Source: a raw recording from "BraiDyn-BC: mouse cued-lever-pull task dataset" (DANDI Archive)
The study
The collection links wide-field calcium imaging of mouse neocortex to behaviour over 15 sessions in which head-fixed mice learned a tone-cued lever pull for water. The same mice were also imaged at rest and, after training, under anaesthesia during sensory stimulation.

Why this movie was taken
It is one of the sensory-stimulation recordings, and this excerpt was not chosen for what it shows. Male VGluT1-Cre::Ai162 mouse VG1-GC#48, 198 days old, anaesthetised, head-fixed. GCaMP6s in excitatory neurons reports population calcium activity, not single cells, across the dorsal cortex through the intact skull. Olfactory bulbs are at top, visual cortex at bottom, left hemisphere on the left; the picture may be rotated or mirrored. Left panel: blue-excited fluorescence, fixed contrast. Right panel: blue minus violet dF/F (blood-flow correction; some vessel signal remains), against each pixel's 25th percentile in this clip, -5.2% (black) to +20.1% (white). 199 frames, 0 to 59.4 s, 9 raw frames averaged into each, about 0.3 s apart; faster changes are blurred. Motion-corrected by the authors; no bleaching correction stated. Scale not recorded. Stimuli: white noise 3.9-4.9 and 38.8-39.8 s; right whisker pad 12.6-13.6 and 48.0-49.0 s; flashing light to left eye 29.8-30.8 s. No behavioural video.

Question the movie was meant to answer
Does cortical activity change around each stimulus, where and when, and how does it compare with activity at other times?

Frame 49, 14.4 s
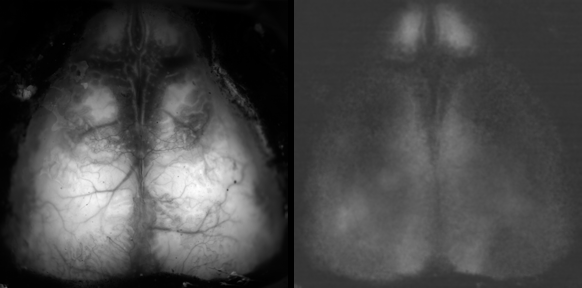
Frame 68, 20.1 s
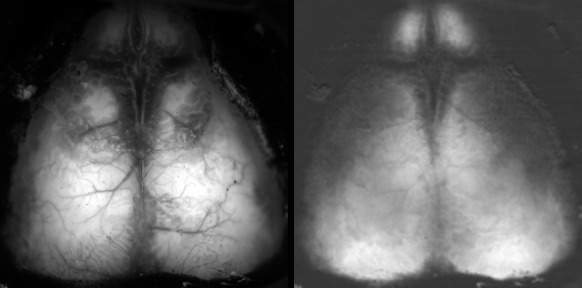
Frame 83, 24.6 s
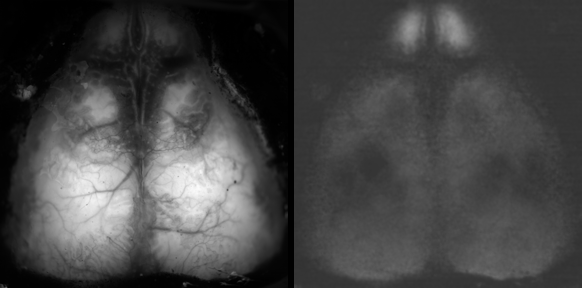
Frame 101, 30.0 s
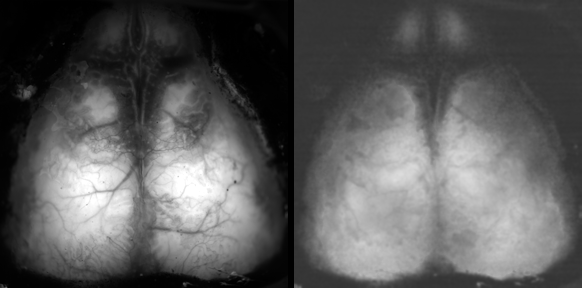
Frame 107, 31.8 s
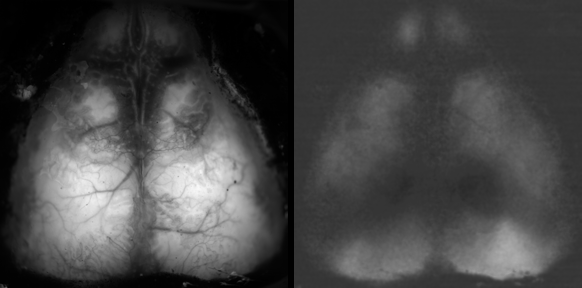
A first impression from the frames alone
Long olfactory bulb plateau that is independent of the cortical up-down cycle. Seen: both bulbs brighten at about 13.5 s, roughly 0.9 s after the first right whisker stimulus begins. They stay high until about 22 s, fade slowly and reach baseline near 33 s, while the neocortex passes through many up and down states. The notes record a similar rise before blood-flow correction. Known: GCaMP6s decay is far shorter than this, so a brief response cannot leave such a plateau. Inference: a sustained drive to mitral and tufted cells is likely, such as an odour, a change in nasal airflow or breathing, or a persistent bulb state set off by an air movement. The second whisker stimulus gave no clear repeat, so the trigger could be unrelated to the whiskers.

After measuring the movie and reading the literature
A long olfactory bulb activation, possibly whisker-triggered
In one anaesthetised mouse both olfactory bulbs lit up about a second after a one-second whisker-pad stimulus and stayed active for about 14 to 20 seconds while the neocortex kept cycling, and the bulbs rose a little after all seven other whisker stimuli examined in three mice.

First, what could not be tested: respiration, the violet channel alone, a sham stimulus, and all whisker trials of the full sessions. The cause is therefore inference.

The long bulb event is real. Both olfactory bulbs brightened abruptly at 13.5 s, about 0.9 s after right whisker-pad stimulation began, peaked at 21.9 s, stayed above half-maximum from 14.1 to 28.2 s and returned to baseline near 33-34 s. The bulbs moved together (r = 0.99) while the neocortex passed at least six peaks. Coupling was weak, not absent (r = 0.26).

Averaging nine raw frames, a percentile baseline and damping of dim pixels can blur, shift or shrink a signal, but none would create an abrupt local rise that is also present in blue fluorescence. Shift was at most 0.06 pixel; flanks rose 3% against 12.7% in bulb. The corrected-to-blue ratio matches equally dim cortex, which indirectly excludes an equal violet rise. Excerpting is the larger limit: one minute of each session, eight whisker trials.

Is it linked to the whiskers? In all seven other whisker trials (four movies, three mice) the bulb rose, by 1.8% on average at 0.6-1.8 s; white noise 3 of 8 and light 3 of 6, mean zero. A circular-shift test gives p = 0.003. Against this: I chose the window after seeing the traces; an earlier window shows nothing; flanking tissue also rises, 7 of 7, and subtracting it leaves 6 of 7 (p = 0.010); blood flow contributes in one movie. The link is likely, but the rises are small.

The plateau itself is rarer. Only 1 of 8 whisker trials cleanly started one. In another mouse a large rise came at 57 s, about four seconds after a whisker onset, and another movie had a long bulb state with no whisker stimulus near. Long states can arise without whiskers, so the discovery plateau may have coincided (0.3).

My reading is that whisker-pad vibration, with air puff occasionally used, slightly changes breathing, nasal airflow or mechanical input, and sometimes tips mitral and tufted cells into a persistent state. Arousal drive or an odour remain possible; the pattern is broad and stable until about 28.8 s but changes as it fades.

In the passages searched, the source paper reports cortical responses and awake bulb activity, not this. The nearest paper opened, PMC4254087, describes long mitral bursts in anaesthetised rats erratically triggered by brief odours. What is left as new is the synchronous, bilateral, population-wide form and its possible whisker trigger.

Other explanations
1. Spontaneous bulb state that happened to start near the stimulus. For: plateau after 1 of 8 whisker trials cleanly; 4 long states in 4 movies, at least one with no whisker stimulus near; a larger rise at 57 s in rec_16131030 came 3.9 s after whisker onset. Against: no rise at other times in the main movie equals the 4.7% discovery rise (maximum 2.5%, itself on the plateau), and smaller whisker rises recur 7 of 7. Likelihood 0.3.
2. Odour by chance or carried by the stimulator's air. For: sustained input would produce it; air puff was occasionally used. Against: bilateral broad pattern, stable to about 28.8 s (r 0.95-0.975 with peak map). The map does change late, r = 0.77 and left/right ratio 2.7 near 31-33 s. Not excluded. Likelihood 0.15.
3. Arousal or basal-forebrain drive. For: basal-forebrain stimulation raises mitral/tufted firing for 2-35 s in anaesthetised mice. Against: white noise does nothing; cortex keeps cycling. Likelihood 0.2, overlapping with the breathing route.
4. Blood flow, motion, focus or illumination. For: violet not shown; shift correlates with the bulb in the main movie (r = 0.62); flanks rise too. Against: shift at most 0.06 px, not whisker-locked (5 of 7, p = 0.11); flanks 3% against bulb 12.7%; damping-matched ratio. For the plateau 0.05; for the small rises 0.15.
5. Slow sensor decay after a brief response. Against: rises until 21.9 s, linear fall, and awake bulb of the same mouse falls up to 6.6% per 0.3 s frame. Likelihood 0.02.

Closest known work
Nearest: PMC4254087 (opened, passages). In urethane-anaesthetised rats mitral cells fire in bursts typically over 100 s, and a brief odour in a silent period can erratically trigger one. Same: brief trigger, long outlasting activity, unreliable triggering. Left as new: both whole dorsal bulbs moving together (recorded cells there were mostly asynchronous), a whisker-pad rather than odour event, and simultaneous view of the cortical cycle.
- PMC3778317 (opened, passages): basal-forebrain stimulation in anaesthetised mice raises mitral/tufted firing for 2-35 s. Differs: electrical trigger, single units.
- PMC12506969 (opened, passages): mice discriminate airflow without whiskers; bulb inhibitory neurons respond to airflow under anaesthesia and fall back to baseline. Differs: cell type, stimulus; no plateau in passages read.
- PMC3610170 (opened, passages): mitral/tufted population imaging; sniffs modulate the whole bulb awake, odour responses have a diffuse part under anaesthesia. Odour evoked.
- PMC4585128 (opened, passages): wide-field bulb imaging with 30 s odour; odour only.
- Abstracts only: PMC7378796 (sniff-locking and brain state), PMC4684409 and PMC4294165 (persistent activity in accessory bulb mitral cells).

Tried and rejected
- Implied violet (blue minus displayed corrected) rises about 5% in bulb. Rejected as a violet measure: the display damps dim pixels and equally dim cortex shows the same ratio.
- A whisker test including the discovery trial gave p = 0.0008; replaced by tests without it.
- Early window 0-1 s: no whisker effect, 3 of 7, p = 0.23.
- Flank-subtracted test: 6 of 7; the 58.2 s trial, cut by the clip end, turned slightly negative (-0.18%).
- Exponential sensor decay rejected.
- Barrel response does not predict bulb size: left minus right barrel +2.8% at 12.6 s (large bulb), +4.75% at 48.0 s (small bulb), and near zero or negative in 3 of 8 whisker trials, so this simple control did not find every whisker trial.
- My earlier statement that plateaus followed 2 of 8 whisker trials is narrowed to 1 clean case plus one ambiguous late rise.
- Breathing rhythm cannot be tested at 0.3 s per frame.

